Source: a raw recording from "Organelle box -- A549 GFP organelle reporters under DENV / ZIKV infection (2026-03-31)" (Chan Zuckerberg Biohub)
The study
Live A549 human lung adenocarcinoma cells, each well carrying one GFP-tagged organelle marker, were imaged in 3D every 6 h on a spinning-disk confocal: two uninfected wells, one Dengue-infected and one Zika-infected well per marker.

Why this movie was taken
It is one of 9 fields from Dengue well C5, in a collection made to follow organelles under infection; 9 Zika fields (D5) and 18 uninfected fields (A5, B5) share its marker and display settings. Left: GFP-tagged CLTA, a marker for clathrin-coated vesicles, as a maximum projection that may not span the whole cell depth (gamma 0.7, fixed contrast, brightest parts can saturate). Right: label-free phase of the same field, one plane, reconstructed from brightfield. Only 4 frames, at 0, 6, 12 and 18 h after the first; filming began a few hours after virus was added, exact delay and dose not given. 0.352 µm per pixel, each panel about 210 µm wide. No channel reports which cells are infected. Cells can move, divide or detach unseen between frames; bleaching, drift and focus are uncorrected. Fields of one well may overlap and are not independent replicates.

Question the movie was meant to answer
In a well given Dengue virus, do the CLTA signal, its distribution, or the cells' shape and number change over 18 h, and does any change differ from that in uninfected wells?

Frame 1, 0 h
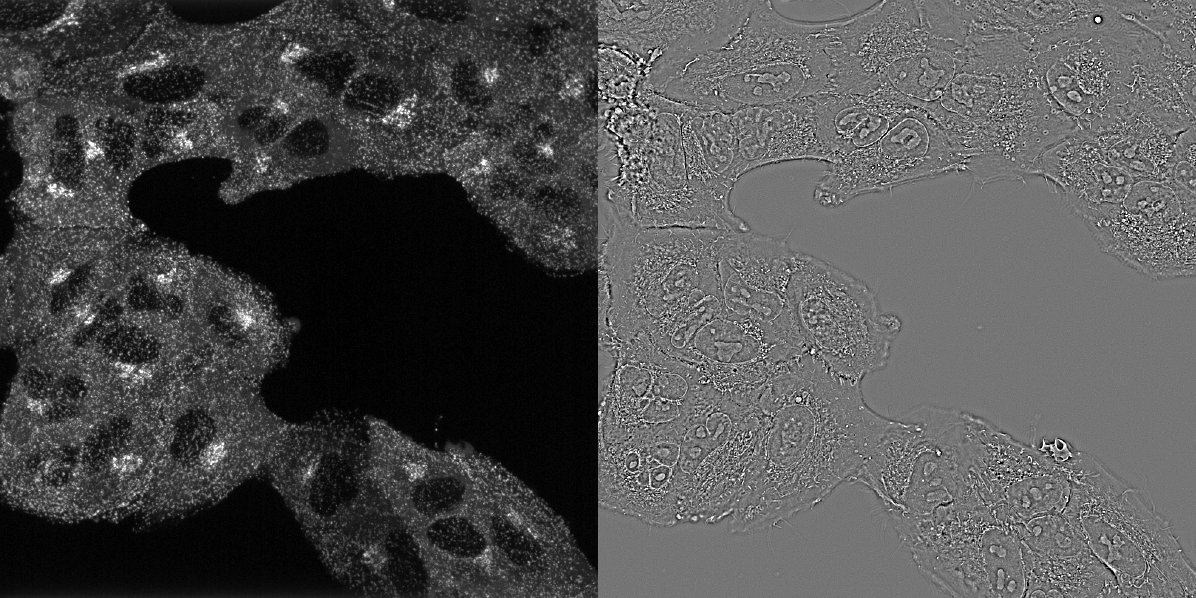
These A549 epithelial cells carry clathrin in two working pools, and both look intact at the start. Clathrin light chain A binds the heavy chains that assemble into coats. At the plasma membrane, coats pull receptors and cargo into vesicles; at the trans-Golgi network and endosomes, they sort cargo such as lysosomal enzymes. Here CLTA-GFP forms fine puncta across each cell, probably mostly surface pits and vesicles, plus a dense cluster beside most nuclei, where the Golgi and recycling endosomes normally sit. A dimmer haze between puncta fits unassembled cytosolic protein. Nuclei exclude this haze, and the puncta over them probably lie on membrane above or below, merged by the projection.

In other work, dengue often enters by clathrin-mediated endocytosis, replicates on remodelled ER and matures through the trans-Golgi, so infection could disturb either pool. Entry may already be partly over, since virus was added hours earlier.

The cells form flat, adherent islands around open substrate, with clear nucleoli and granular cytoplasm in phase. One edge cell carries a small bleb, and a coarse, granular patch at one margin may be a stressed cell or debris. Neither identifies infection, so this is a baseline for the field, not a pre-infection state.

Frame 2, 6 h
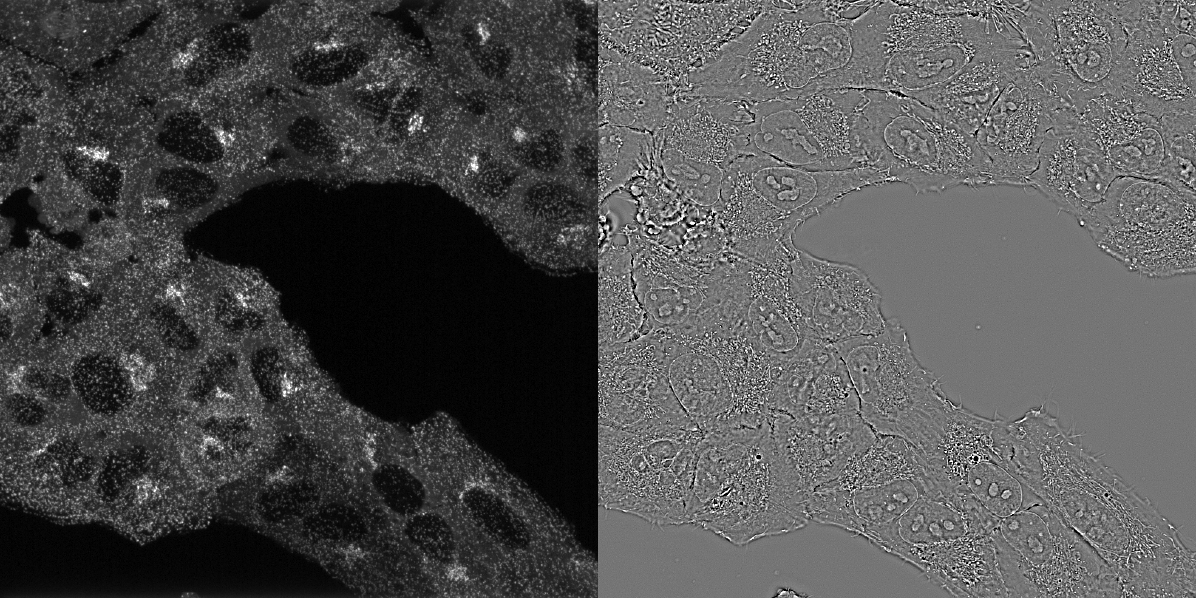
The epithelial sheet has rearranged while its clathrin system stays organised. Cells have filled the inlet between the upper and lower groups and broadened the narrow bridge at the lower island, so they now cover about 72% of the field, up from 66%, probably by crawling and spreading. The upper free margin now forms a smooth arc, which in other epithelia often reflects actomyosin tension along the edge.

Division probably contributes too. In the top corner, one coarse, granular cell has no dark nucleus, narrow gaps have opened along its borders, and CLTA marks a round, faintly fibrous body inside it. Clathrin sits on the spindle in mitotic cells in other work (PMC7875487), so this is probably a spindle seen obliquely, though no chromosome marker confirms it.

Most cells keep CLTA puncta and a dense cluster beside the nucleus, so coats still assemble at both sites, though still images cannot report uptake rate. No sheet-wide loss or dispersal of clathrin is evident.

The edge bleb is gone. Coarse, blebbed material again lies at the left margin, beside small gaps, but next to different neighbours, so it may not be the same cell as before. Some rounded blebs hold only dim, diffuse CLTA, consistent with cytosol pushed out without coats. That suggests a stressed or dying cell, but one such spot cannot be tied to dengue.

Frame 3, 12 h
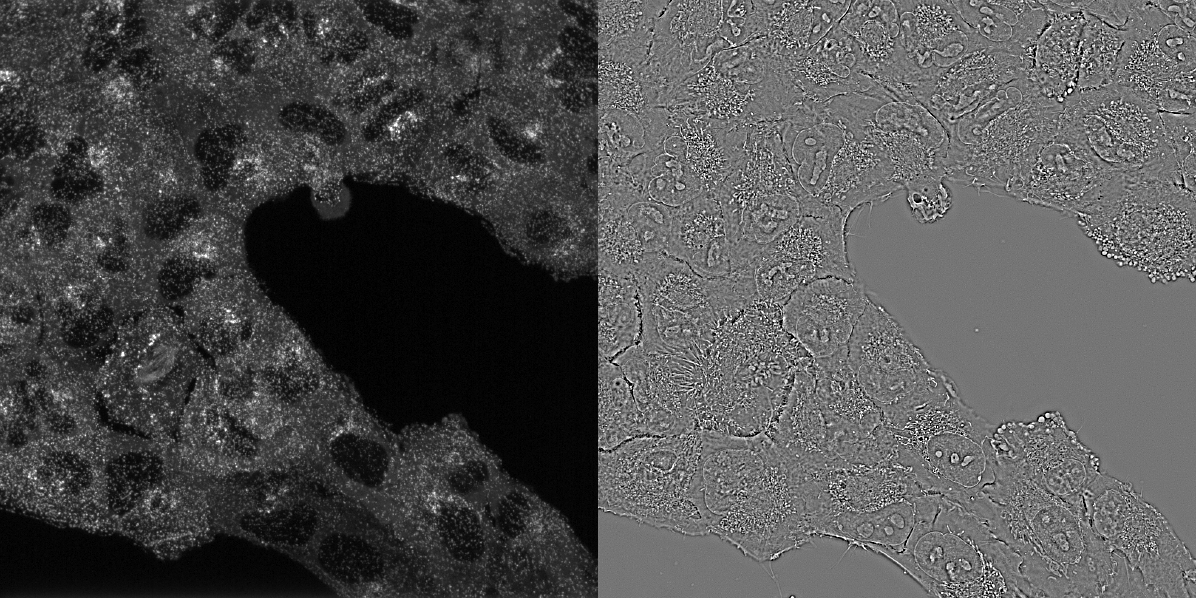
At least one more cell has probably entered mitosis. In the lower-left sheet, CLTA marks a fibrous, spindle-shaped body roughly 15 µm long in a cell with no dark nucleus, and phase shows coarse granules within a sharp border and fine radial lines beside it, perhaps retraction fibres. In other work, clathrin joins TACC3 and ch-TOG to crosslink spindle microtubules (PMC7875487), so this is probably a spindle; no chromosome marker confirms it. Near the upper margin of the field, two coarse, granular halves without clear nuclei meet at a straight border, possibly a cell finishing division. Some cells here are therefore still cycling.

The sheet has closed the gaps around the blebbed material at its left margin, which is gone, and advanced into the head of the open bay. The stressed cell may have been extruded or detached.

A rounded, vacuolated body with mostly diffuse CLTA now protrudes from the upper margin of the bay, and two other edge cells have beaded borders, suggesting local stress or blebbing. Uninfected cells in this experiment also show such borders, so they are not a sign of dengue. Puncta persist, but many perinuclear clusters look looser and dimmer, continuing a decline that began by 6 h. Uninfected fields lose their brightest CLTA to a similar degree over the same time, so bleaching, crowding or focus explain it more simply than Golgi or endosome dispersal by the virus.

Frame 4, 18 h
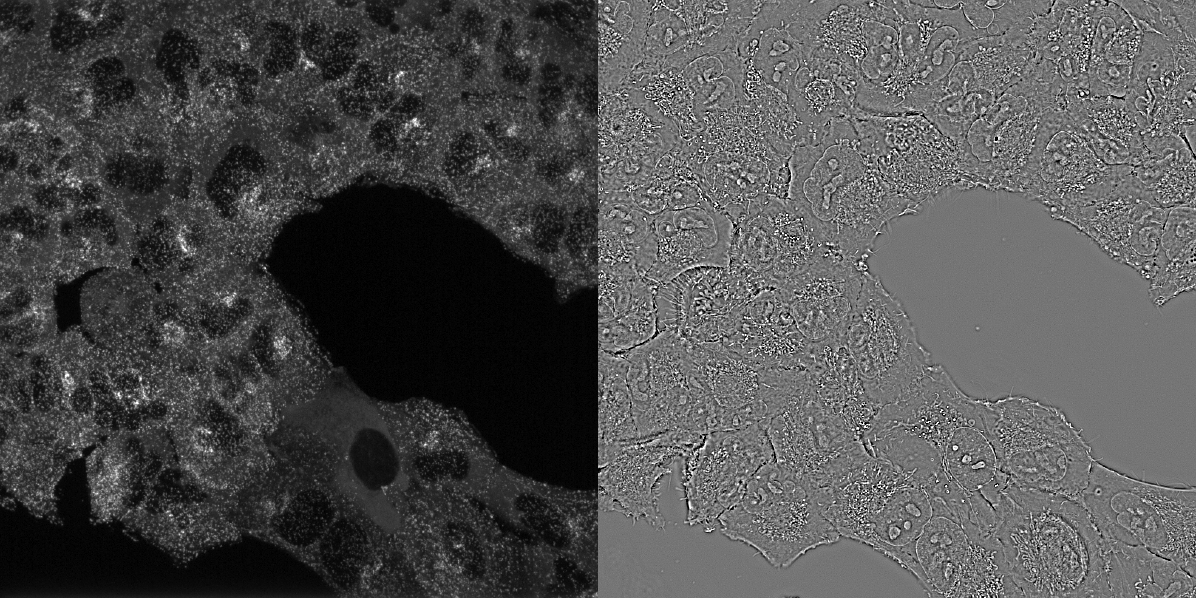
One cell near the lower bridge has lost nearly all its CLTA puncta since 12 h. Its nucleus, with three distinct nucleoli beside a patch of granular cytoplasm, can be followed from 6 h, and at 12 h this cell still carried puncta, including those over the nucleus, and a perinuclear cluster. Now CLTA is smooth throughout, except for a small bright spot beside the nucleus, and its fine-scale contrast is several-fold below that of its neighbours. Because free GFP would enter the nucleus and this nucleus stays dark, the tag is probably still on large, unassembled clathrin complexes. The haze has not clearly risen as the puncta went, so some CLTA may also have been lost. Coats have probably come apart or stopped forming, through stress, early death or infection; a fixed difference in tag expression no longer explains it. Phase shows the nucleus and cell outline intact.

The earlier spindle is gone. Elsewhere at the left, a rounded cell without a clear dark nucleus pulls back from its neighbours, leaving a gap crossed by fine fibres in phase, probably another mitosis.

The sheet narrows the bay as its margins advance, while a second small gap opens at its lower left edge. The protruding body has vanished. Some compact perinuclear clusters remain, but the brightest CLTA is no stronger than at 12 h. Uninfected fields end with a similar loss, so it does not point to dengue. No sheet-wide clathrin loss or cell death appears.

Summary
CLTA, a clathrin light chain, reports where coats assemble: surface pits and vesicles appear as scattered puncta, and sorting sites on trans-Golgi and endosomes probably form the dense clusters beside nuclei. At 0 h both pools are clear in nearly every A549 cell. By 6 h the cells fill the upper inlet and broaden the lower bridge, probably by crawling and spreading, while both pools persist; one cell in the top corner is probably in mitosis. At 12 h the blebbed material at the left margin is gone and the sheet is closed there. Another cell carries a CLTA-marked probable spindle, and many perinuclear clusters look looser and dimmer. A rounded, vacuolated body protrudes from the upper margin, and two edge cells have beaded borders. By 18 h that body is gone and some clusters are compact, though generally less prominent than at 0 h. One cell near the lower bridge, punctate at 6 and 12 h, has lost nearly all its puncta, and another appears rounded, probably in mitosis. The sheet keeps narrowing the bay, although small gaps open at the left.

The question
The movie answers this partly. Within this field, CLTA puncta persist at 0, 6, 12 and 18 h, with no sheet-wide loss of clathrin. The brightest CLTA, mostly the perinuclear clusters, dims steadily, to about 75% of its starting level by 18 h. It falls to 69–75% in two other dengue fields and to 70–74% in three uninfected fields, so this decline gives no sign of an infection effect; bleaching, crowding and focus are enough to explain it. Cells cover 66% of the field at 0 h and 77% at 18 h; the uninfected fields also fill in, from 41–59% to 75–78%. Nuclei look more crowded, but division and migration across the field edges cannot be separated, so cell number is unresolved. No widespread rounding or death appears, and beaded borders occur in uninfected cells too. One cell shows a strong change in distribution at 18 h, and no comparable cell was found in the other two dengue or the three uninfected fields examined. A single cell cannot be tied to dengue, no channel identifies infected cells, and six fields from three wells cannot exclude a small effect.

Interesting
1. Between 12 and 18 h, one cell lost nearly all its CLTA puncta, leaving smooth signal excluded from its nucleus and one bright perinuclear spot. Its three-nucleoli nucleus can be followed from 6 h, so this is a change in one cell, not a fixed difference in expression. Coats have probably come apart or stopped forming; the cause is unknown. Staining clathrin heavy chain, AP-2 and dengue NS3 or E, with a transferrin uptake assay and a viability dye, would separate stress, early death and infection.

2. At 12 h, and less clearly at 6 h, CLTA marks a fibrous body in a cell without a dark nucleus, as expected if clathrin crosslinks spindle microtubules (PMC7875487). I am fairly confident at 12 h. Tubulin and DNA dyes with imaging every few minutes would test this, and would show whether the rounded cell at 18 h is also dividing.

3. Blebbed material lies at the left margin at 0 and 6 h, though perhaps not the same cell, and disappears by 12 h as the sheet closes the gap. Neighbours may have extruded a dying cell, or it may have detached first. Confidence is low. Faster imaging with a caspase reporter and an actin label, plus viral staining, would show the order and whether infection matters.

